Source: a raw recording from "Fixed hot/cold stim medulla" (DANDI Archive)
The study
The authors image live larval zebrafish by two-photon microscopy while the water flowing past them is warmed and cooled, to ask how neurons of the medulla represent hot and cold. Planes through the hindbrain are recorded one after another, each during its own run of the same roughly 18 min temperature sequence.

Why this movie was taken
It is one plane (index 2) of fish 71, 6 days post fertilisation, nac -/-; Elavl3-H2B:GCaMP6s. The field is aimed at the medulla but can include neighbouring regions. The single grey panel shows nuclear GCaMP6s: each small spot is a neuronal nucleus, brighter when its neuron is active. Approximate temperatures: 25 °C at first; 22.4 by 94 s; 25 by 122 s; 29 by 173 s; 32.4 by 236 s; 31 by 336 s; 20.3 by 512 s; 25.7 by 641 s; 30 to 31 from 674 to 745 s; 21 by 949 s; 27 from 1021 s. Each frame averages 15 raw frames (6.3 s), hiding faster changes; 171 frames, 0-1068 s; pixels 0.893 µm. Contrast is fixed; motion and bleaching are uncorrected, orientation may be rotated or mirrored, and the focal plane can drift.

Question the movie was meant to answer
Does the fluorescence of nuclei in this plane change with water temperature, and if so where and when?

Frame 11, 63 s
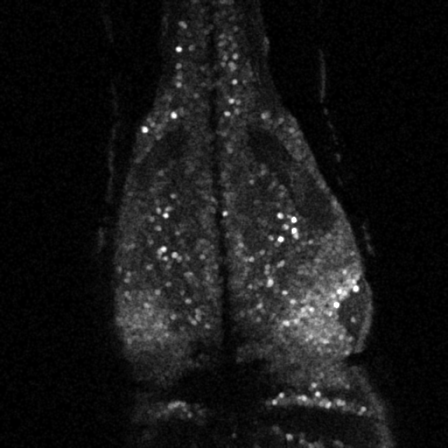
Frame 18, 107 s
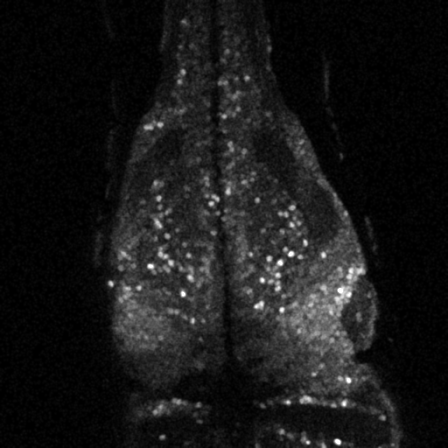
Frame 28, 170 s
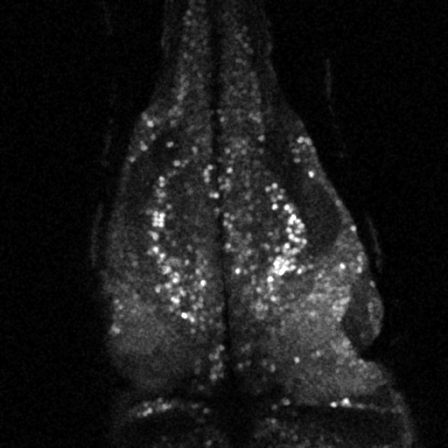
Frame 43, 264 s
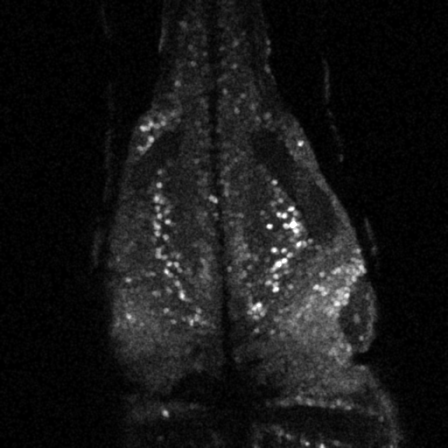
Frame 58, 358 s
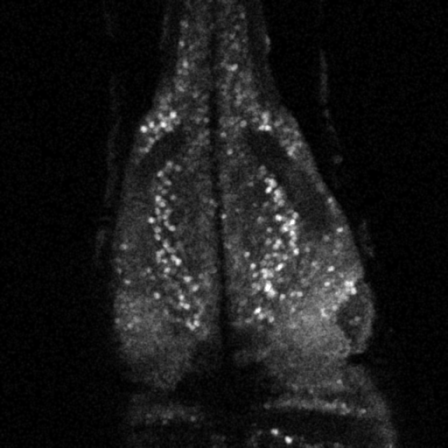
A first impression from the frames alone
Possible ordered, spatial recruitment of granule-like cells during cooling, with last-on, first-off order on rewarming. In both long coolings the first strong nuclei lie along the edge beside the lateral lobe (364-396 s and 880-911 s). Nuclei farther rostral and medial join as the water nears 21-23 °C (427-452 s and 942-974 s). In the short cooling, which also reaches about 22.4 °C, the rostral crescent is intense at 88 s. When rewarming starts at 509-515 s the rostral cells dim while the nuclei beside the lobe stay intense. This could reflect graded cold thresholds laid out in space, rather than one population with a common gain. Input territory, sensor level or tilt could also produce the order.

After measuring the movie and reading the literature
Do outer-edge cells answer cooling first? Weakly
A dense group of probable cerebellar cells in young zebrafish brightens whenever the water cools; cells at its outer edge tend to rise slightly earlier, but they are also brighter to start with and often hit the display limit, so a map of cold thresholds is not shown, and the claim that they switch off last could not be tested.

The tests this claim most needs could not be run: unclipped raw data, a red nuclear reference to separate brightness from activity, and a depth-matched off phase. What follows is therefore limited to timing in clipped, 6.3 s averages of two fish.

A dense lateral mass of small nuclei, probably cerebellar granule cells (identity inferred from position), brightens in all three coolings. The reader saw cells beside the lobe come on first and go off last.

First-on is partly there. In the main movie edge cells precede the crescent median in 19 of 24 cell-coolings, from fewer than ten cells, by 10-15 s in pooled traces. Two of three bootstrap intervals include zero. Across the whole population, rostral cells rise later (+2.38 s/10 um, p 0.012), but this falls to +0.88 (p 0.36) once starting brightness is included.

Brightness is the difficulty. Edge cells begin 1.5 to 2 times brighter and nearly all reach the display ceiling. Imposing that gain and ceiling on crescent cells reproduces the lead in one of three coolings, not in the other two. Among unclipped cells the lead is nil in the short cooling and survives in the long ones with two to four edge cells. A fixed brightness cut strengthens the order, as an eye would see it. Yet starting brightness may itself be tonic activity at 25 C, so correcting for it can over-correct. I cannot separate these.

The order along the edge did not repeat in plane 4 of the same fish (-4, +16, -31 s). A related, broader pattern, lateral before medial, is consistent in fish 62 (6 of 6 side-by-cooling tests) and mixed in fish 71 (8 of 12; alone p 0.13). Pooled it is about 2 s per 10 um (p 0.003, or 0.068 unadjusted under a rotation null), small beside a cell-to-cell spread near 27 s.

Last-off is not supported: retained brightness does not differ significantly between zones, and the focal plane moves in the same frames. In the first long cooling the crescent begins dimming near 452 s, while the water is still cooling.

Averaging blurs order below 6 s; the fixed 8-bit contrast and focal shifts could produce part of the apparent order, and all of the off order. So: wide scatter is shown, a weak outer-first tendency is possible, and a spatial map of cold thresholds is untested and, for the edge-to-rostral direction, unlikely. The nearest known result is the weak functional gradients of granule cells in optokinetic behaviour (PMC5701187); granule-cell thresholds differ for light (PMC11255392). No paper from this dataset was found. A temperature-onset gradient would be the new part, and it needs more fish.

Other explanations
1. Real weak outer-to-inner onset gradient (input territory, cell age or tonic cool drive), about 2 s/10 um pooled. For: pooled n 739 cell-coolings, unadjusted -2.17 (p 0.003), independent-baseline -2.04 (p 0.003; rotation null 0.002), unclipped -2.19 (p 0.003); fish 62 6 of 6. Against: unadjusted pooled rotation null p 0.068; fish 71 alone -1.29 (p 0.13; rotation 0.37), independent-baseline -1.14 (p 0.20), same-window baseline -1.53 (p 0.047); fish 62 drives it; cells are repeated across coolings, so p values are optimistic. About 30%.
2. The reader's specific account, absolute cold thresholds mapped from lobe edge to rostral crescent. For: unadjusted rostral slope in the main movie +2.38 (p 0.012) and pooled +1.33 (p 0.009). Against: both vanish or reverse after baseline adjustment (+0.88; -0.26, and -0.96 with same-window baseline); median half-rise temperatures by thirds of the axis are 23.1-23.7 C in both long coolings; plane 4 long-1 reverses. No experiment here separates threshold from gain or rate. About 10%.
3. Different dynamics: the edge peaks at 69 s, crescent at 88 s in the short cooling, and 917 against 974 s in long-2, but both at 452 s in long-1; clipping could cause it. About 5%.
4. Focal drift causing the onset order: correlation is high through most of each rise, but the pre-cooling frames of long-1 are poorly matched (0.77-0.91). About 5%.
Thermal lag across 50 um takes well under a second (inference) and is excluded.

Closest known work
PMC5701187 (opened), nearest: larval zebrafish granule cells in optokinetic behaviour, heterogeneous single cells with weak spatial gradients along the population's minor axis (rostro-medial cells more rectified and positive). Same: probable cell class, weak gradient under wide scatter. Differs: visual stimulus; response sign, not onset.
PMC11255392 (passages opened): granule cells with mostly sustained luminance responses that differ in threshold and saturation. Differs: light; the passages read give no spatial order.
PMC10368569 (review, passages opened): medial progenitors give corpus cerebelli, lateral ones eminentia granularis, granule cells; a possible territory basis. 
Left as new, if real: a temperature-onset gradient. It is not established here.

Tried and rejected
My first version called the order an artefact; rejected after a check, because clipping and baseline do not explain all coolings and baseline may itself be activity. Whole-movie fixed ROIs rejected as a sole test because of drift. Peak time and late/peak retention against position: no relation. Short/long amplitude ratio against position: rho -0.07. Per-cell order between coolings: plane 2 S-L1 rho 0.50 (n 19, p 0.03), L1-L2 0.48 (n 30, p 0.007), S-L2 0.25 (n 19, p 0.29); plane 4 L1-L2 0.09 (n 29, p 0.64), so stable ordering is not established. Positive control: an added -2 s/10 um slope was recovered as -2.82 against -0.82 without it. A check failed (syntax) and was rerun as 31. Not run: matched-depth test of switching off (focus moves in the same frames), unclipped raw data, red reference, granule markers.

